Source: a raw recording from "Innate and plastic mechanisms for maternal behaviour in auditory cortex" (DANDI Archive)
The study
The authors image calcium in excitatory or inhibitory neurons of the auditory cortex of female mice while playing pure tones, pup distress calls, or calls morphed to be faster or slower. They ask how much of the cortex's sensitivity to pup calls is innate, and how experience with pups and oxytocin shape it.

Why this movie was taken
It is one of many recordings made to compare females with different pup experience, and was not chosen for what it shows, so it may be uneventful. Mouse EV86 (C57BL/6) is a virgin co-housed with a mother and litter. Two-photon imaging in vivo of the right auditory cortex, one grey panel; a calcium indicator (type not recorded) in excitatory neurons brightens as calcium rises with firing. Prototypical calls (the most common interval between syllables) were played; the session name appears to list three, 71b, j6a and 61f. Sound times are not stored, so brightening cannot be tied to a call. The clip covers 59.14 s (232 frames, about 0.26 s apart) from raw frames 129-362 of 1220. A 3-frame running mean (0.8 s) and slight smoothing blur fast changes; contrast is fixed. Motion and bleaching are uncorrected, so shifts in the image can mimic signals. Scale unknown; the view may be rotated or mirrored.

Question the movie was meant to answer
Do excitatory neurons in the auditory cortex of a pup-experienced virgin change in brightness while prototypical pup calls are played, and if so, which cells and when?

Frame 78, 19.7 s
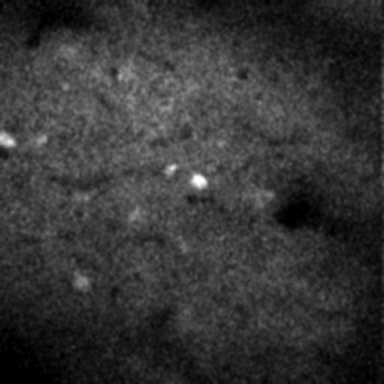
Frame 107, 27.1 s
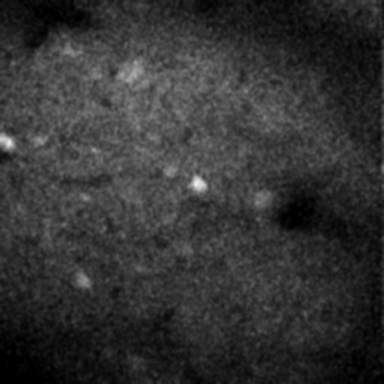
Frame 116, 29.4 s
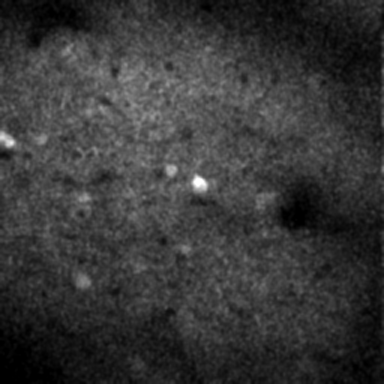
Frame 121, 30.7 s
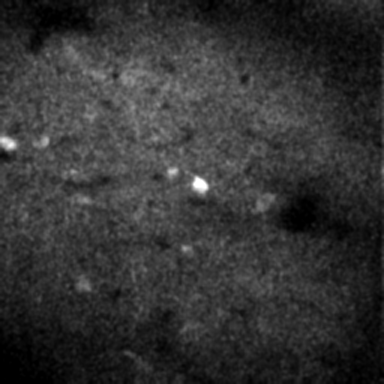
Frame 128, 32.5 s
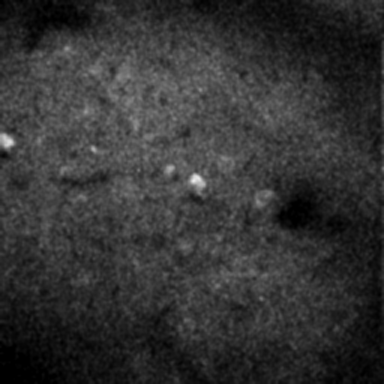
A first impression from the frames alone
The active set of neurons turns over near 19-20 s. Seen: before about 20 s the recurrently bright cells are the triangular neuron (three events), the central cell with its dendrite, the compact cell and the inner edge body. Within about one second (18.7-19.7 s) the triangular neuron, the central cell and the inner body all fall. The two-part cell first appears at 20.2 s and the ring-shaped neuron is clear only from about 35 s. In the sheets the triangular and central cells do not return in the last 39 s. Inference: this could be an ensemble switch, from a change of cortical state, adaptation to repeated calls or a different call file. A small lasting change of depth is the main rival. The inner body's return at 38.9 s without the central cell argues against one simple depth step.

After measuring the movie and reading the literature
Some neurons fall silent; no network-wide switch
In one minute of a mouse's hearing cortex, four of 15 measured cells dimmed around 18-20 s and two of them did not come back in the clip, but the rest did not change together, and because the imaged slice of brain also shifted slightly, this is not good evidence for a switch of the active network.

The first reader saw the bright neurons change near 19-20 s and suggested an ensemble switch. The decisive tests, a z-stack and logs of sound and behaviour, do not exist for this movie, and 0 of 37 late blocks match early background texture as well as the median early block does. So the imaged plane may differ, and neither reading can be closed.

What is seen: 4 of 15 measured cells fall together. The triangular neuron is silent after 19.7 s and the central cell after 18.4 s; the inner body falls at 19.2 s but returns at 38.7 s, and the lower-left cell has weak later events. The compact cell is wrongly listed: it fires once, at 10.2-12.8 s. The falls are decays of bouts that peaked at 16.9-18.7 s. New cells start at scattered times.

'Switch' is too wide a word. In hand-drawn regions a split this strong is unremarkable (p=0.37), and the other 11 show no step (p=0.55). Automatic regions do pick 19.5 s (p=0.025), so something changes, carried by a few cells.

Depth is the serious rival. In rec_15980635, the same field, central and inner return dimly together only when the image shifts by about 4.7 px and an always-lit cell dims. In the main movie, background texture changes near 17-20 s, more strongly near the early cells than far from them, and before 19 s the central cell's brightness follows the depth-like axis (r=0.71). Against depth as the whole cause: for 8 of 8 early blocks, the late block best matched on that axis and three always-lit cells has a much dimmer central cell (0.101-0.171 against 0.002-0.021) and a dimmer inner body. Ten of 37 late blocks lie within the early range of texture similarity and still show no central cell (at most 0.035). An earlier single-axis match was imperfect, because the always-lit cell was dimmer there.

My reading, inferred: a few sparsely firing neurons ended a bout, two stayed quiet for the 39 s left in the clip, and a slight plane change sharpened the contrast. Cause, and any link to pup calls, are untested. Averaging three frames blurs timing but cannot create the silence; a single plane and a short excerpt could exaggerate it.

Changing membership of the active set from minutes to weeks, with focal shift as a confound, is already published (PMC8376248). One event in one movie adds little, and the source paper's full text could not be checked.

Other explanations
1. Depth or plane shift is the main cause (about 30%). Seen for it: the texture results above; far texture moves toward rec_15980635, r 0.707, 0.740, 0.754, 0.764 at 0-4, 10-19, 20-30, 49-59 s; in that recording central and inner return dimly together during a 4.7 px sideways shift (r 0.74; with shift 0.65 and 0.74) while an always-lit cell dims (r -0.82) (frames 104-119). This weakens the first reader's argument that the inner body's lone return excludes depth. Against: proxy matching, 8 of 8; lower-right texture equally like rec_15980635 before and after (0.934, 0.934); always-lit cells continuous (0.559 to 0.557). Joint return there could also be movement-linked firing.

2. Ensemble or state switch (about 6%). For: four falls within 1.1 s at half-height; automatic-ROI p=0.025. Against: hand-ROI scan p=0.37, other 11 cells p=0.55, decorrelation p=0.49, scattered onsets, lone return of inner.

3. Adaptation or a new call file (about 5%). Not testable without sound times.

4. Lateral motion or bleaching (about 1%). Shifts are within about 3 px and registered; the inner cell recovers.

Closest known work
Nearest, PMC8376248 (opened in passages): in layer 2/3, 'only a small proportion of neurons were repeatedly active across sessions from minutes to weeks'; z-displacement is named as an alternative reason for losing a neuron. Same: changing membership of the active set, same confound. Differs: visual cortex, three planes, 5-minute sessions. Left as new here: only one example on a seconds scale in auditory cortex, with cause unknown, which adds nothing established.
PMC6968873 (opened in passages): spontaneous activity in mouse auditory cortex has a stable core and variable periphery. Differs: days to weeks.
PMC7318612 (opened in passages): axial motion changes ROI brightness; small for somata, large for small structures. Differs: visual cortex, boutons.
PMC4697675 (not opened, abstract only): cites discrete response states in auditory cortex. Differs: responses to brief sounds.

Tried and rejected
- First registration script failed on an unsupported argument; rerun in a check.
- Vessel contrast as a depth gauge: noisy, no step.
- Early-vs-late axis from the main movie: circular in its own windows; only held-out windows read.
- Whole-field texture change point at 19.2 s: partly glow from active cells, since upper-left texture also jumps at 38.4 and 48.6 s when the inner body turns on and off; hence the near/far split.
- Turnover test p=0.002 at 19.5 s: split chosen after looking, and depth-sensitive cells included; replaced in a check.
- Single-axis plane match: always-lit cell brightness did not match; replaced by the multi-proxy match. The triangle is uninformative in that match because it is often quiet early too.
- Could processing produce it? The 0.8 s running mean rounds and slightly lengthens the falls and hides their exact order, but cannot silence a cell for 39 s. Fixed contrast is not a cause, as traces were used. A single optical plane can make cells vanish (rival 1). The clip is 232 frames out of 1220, so 'never returns' holds for 39 s only.

